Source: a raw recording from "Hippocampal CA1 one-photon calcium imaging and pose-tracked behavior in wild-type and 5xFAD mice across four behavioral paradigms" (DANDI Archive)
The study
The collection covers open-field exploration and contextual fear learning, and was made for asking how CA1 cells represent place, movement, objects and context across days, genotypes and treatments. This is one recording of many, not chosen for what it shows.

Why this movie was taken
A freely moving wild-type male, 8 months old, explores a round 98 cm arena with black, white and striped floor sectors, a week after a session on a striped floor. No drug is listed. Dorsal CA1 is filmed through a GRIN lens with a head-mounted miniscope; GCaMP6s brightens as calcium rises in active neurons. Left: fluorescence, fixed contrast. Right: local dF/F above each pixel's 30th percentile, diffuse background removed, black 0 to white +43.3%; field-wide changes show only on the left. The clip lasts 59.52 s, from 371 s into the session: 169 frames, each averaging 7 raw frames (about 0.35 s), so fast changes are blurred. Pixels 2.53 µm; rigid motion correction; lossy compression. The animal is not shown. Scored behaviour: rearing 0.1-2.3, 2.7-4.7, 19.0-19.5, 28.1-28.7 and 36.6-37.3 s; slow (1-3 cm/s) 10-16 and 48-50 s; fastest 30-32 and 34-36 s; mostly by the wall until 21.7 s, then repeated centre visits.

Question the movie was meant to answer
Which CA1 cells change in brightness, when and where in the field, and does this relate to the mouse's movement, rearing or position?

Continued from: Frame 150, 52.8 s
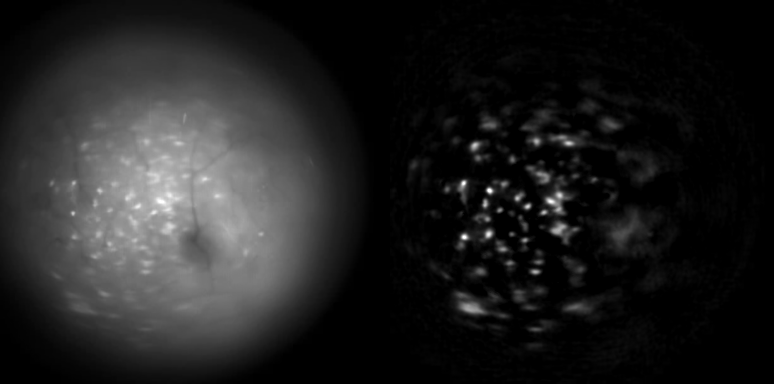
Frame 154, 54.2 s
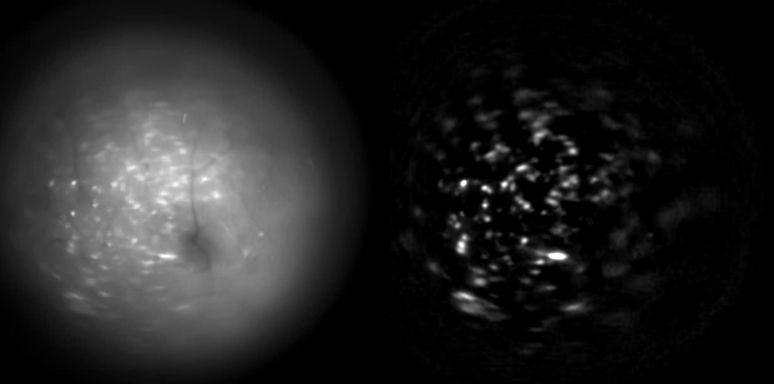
CA1 carries the broad recruitment through another handover instead of ending it together, and one cell comes to dominate. This cell, beside the lower edge of the shadowed patch, appears at 53.1 s, nears the display ceiling by 53.5 s and stays there to 54.2 s. Its steep rise and hold fit a strong burst, probably with further spikes, since GCaMP6s decay alone could keep it bright for much of this second. Its faint extension to the left could be a dendrite or a blurred neighbour.

An arc of upper cells and a chain in the middle also strengthen by 53.5 s and largely hold, while a left-hand pair grows more gradually. Meanwhile the cluster beside the shadowed patch keeps fading, as do several lower-middle cells. The switch happens while the mouse stays within the white sector of the centre, about 1.5 s after entering it, so sector entry alone did not trigger it; finer position or heading could.

The cloud across the vessel gives way to small spots by 54.2 s, so refocusing probably contributes there, but it poorly explains one isolated cell's surge.

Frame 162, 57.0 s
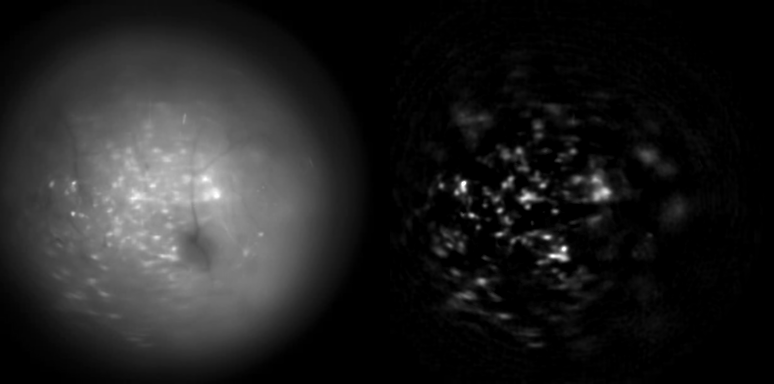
CA1 hands its broad recruitment on to smaller local groups over about 2 s, as the mouse leaves the white sector, crosses the striped one at 55.3-56.3 s and returns to the wall at 56.5 s, with no rear or slow bout. The dominant cell beside the shadowed patch stays near the display ceiling to about 56.0 s, roughly 2.5 s after its surge, so continued firing is now more likely than one burst with GCaMP6s decay. It spans two floor sectors, so neither floor alone explains it, and it weakens around the exit from the centre as a neighbour at its upper edge switches on by 56.7 s.

The upper arc and lower-left band fade from 55.3 s, and the left-hand pair follows. Meanwhile a short row above the dominant cell appears by 55.3 s and holds. In the middle chain, one stretch peaks near 55.3 s, then gives way to cells below it. This turnover favours changing input, perhaps from place or heading, over a shared off-switch.

A cluster across the vessel builds from 55.3 s and dominates by 56.7 s. Its distinct bright cores suggest real cells firing, but it carries a broad halo and the main vessel beside it loses contrast, so neuropil or refocusing also contributes.

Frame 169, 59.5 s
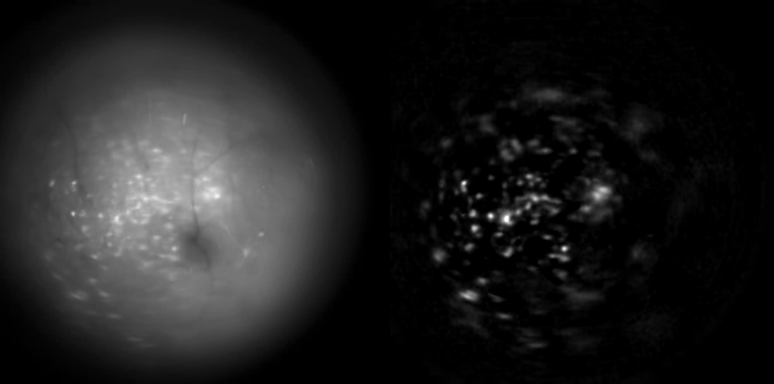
CA1 keeps turning over to the end of the clip, handing activity between a few cells rather than recruiting widely. A left-hand cell, just below the bright left pair, switches on at 57.7 s and has weakened by 58.8 s, which suits a brief burst followed by GCaMP6s decay. By 58.8 s, just after the mouse re-enters the centre at 58.3 s, another cell nearer the middle has become the strongest. It lies where the left part of the arc was bright at 25.5-30 s, so cells can rejoin after long silence. It holds to 59.5 s as a neighbour joins, while the middle chain spreads into an arc. The row beside the shadowed patch fades gradually.

The cluster across the vessel dims by 58.1 s, then returns broader and less sharply cored. With the background dimmer, refocusing or neuropil probably shapes that return, but it poorly explains single-cell onsets.

No rear or slow bout is scored here. Across the clip, strong recruitment followed some rears but not others, its members varied, and it also occurred without them. Changing place or heading remains plausible, but zone times alone cannot test it; that needs the tracked path and many repeated visits.

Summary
Dorsal CA1 passes activity between overlapping sets of cells, while spike-driven calcium entry brightens GCaMP6s and slow decay leaves a trace lasting a second or more. The active pattern keeps most of its likeness for about 1 s (r about 0.8), little by 5 s (0.26) and almost none by 10 s. Activity was widespread at 0 s, surged at 3.5 s in the second rear, then narrowed and changed membership at 6.0-7.4 s. Recruitment broadened at 10.3-12.4 s as the mouse slowed, changed again at 15.2-16.3 s, and rose after the rear at 20.2-20.5 s. The strongest recruitment of the clip built from 21.3 s, through the first centre visit, and peaked at 25.5 s just after the return to the wall. A smaller rebound followed the next rear, at 29.8 s. Activity thinned during both fast bouts and broadened at 37.6-38.6 s, when landing and centre entry coincided. A lull at 41.5-46.1 s, during sustained running mostly by the wall, ended in broad recruitment by 47.8 s, with another wave from 52.1 s after entry to the white sector. Turnover continued to 59.5 s. Opposite changes among neighbours favour separate firing, although refocusing probably shaped many diffuse patches.

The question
The movie answers this partly. It shows clearly which visible cells change and when: mostly soma-sized cells left of the main vessel, with diffuse signals across it. No simple link to behaviour emerges. Speed did not predict how many cells were active: the quietest stretch (41.5-46.1 s) fell during running at 16-23 cm/s, and the busiest (22-26 s) at 17-18 cm/s. In other mice, CA1 calcium events were more frequent in running than rest but did not track speed consistently (PMC6435325). The number of active cells rose after the rears ending at 2.3, 19.5 and 37.3 s but fell after those at 4.7 and 28.7 s, and the members differed each time; this mouse's earlier session shows no consistent rise after rears either. Broad recruitment accompanied or preceded both slow bouts, but few cells were shared between them. Zone changes often lay close to large changes (21.7, 24.9, 37.3, 39.3, 51.4 s), yet centre entries did not consistently raise activity, and the first two crossings of the striped sector (22.6 and 29.0 s) resembled each other no more than other moments equally far apart. Place coding therefore remains possible but unshown.

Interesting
1. One left-hand cell, at the same position each time, is bright in the first slow bout (11-17 s) and again from 46.8 s through the second, which suggests a preference for immobility. But it also lights at 23.4 s at about 17 cm/s in the centre, and its second onset precedes the scored slowing. Place, heading or another input may fit better; confidence is low. Extracted traces against the tracked path over the whole session would test this.

2. Some cells stay bright far longer than one burst should: an upper cell from 0 s to beyond 22 s, and a lower-left cell from 28.7 s to about 40 s, across two fast bouts, a rear, several floor sectors and both wall and centre. Repeated firing is likely, but its cause is unknown; interneurons or broadly tuned pyramidal cells are candidates. Cell-type labelling with faster imaging or electrophysiology could separate these.

3. A far-left spot and one across the vessel stay bright in raw fluorescence throughout, with little dF/F. The far-left spot keeps its place and its roughly 10 µm width, while its brightness above the surround drifts by about a third over tens of seconds. They could be indicator-overfilled cells, autofluorescent material or tonically active neurons. Confidence in their constant presence is high, in the cause low. Histology for nuclear GCaMP and lipofuscin would help.

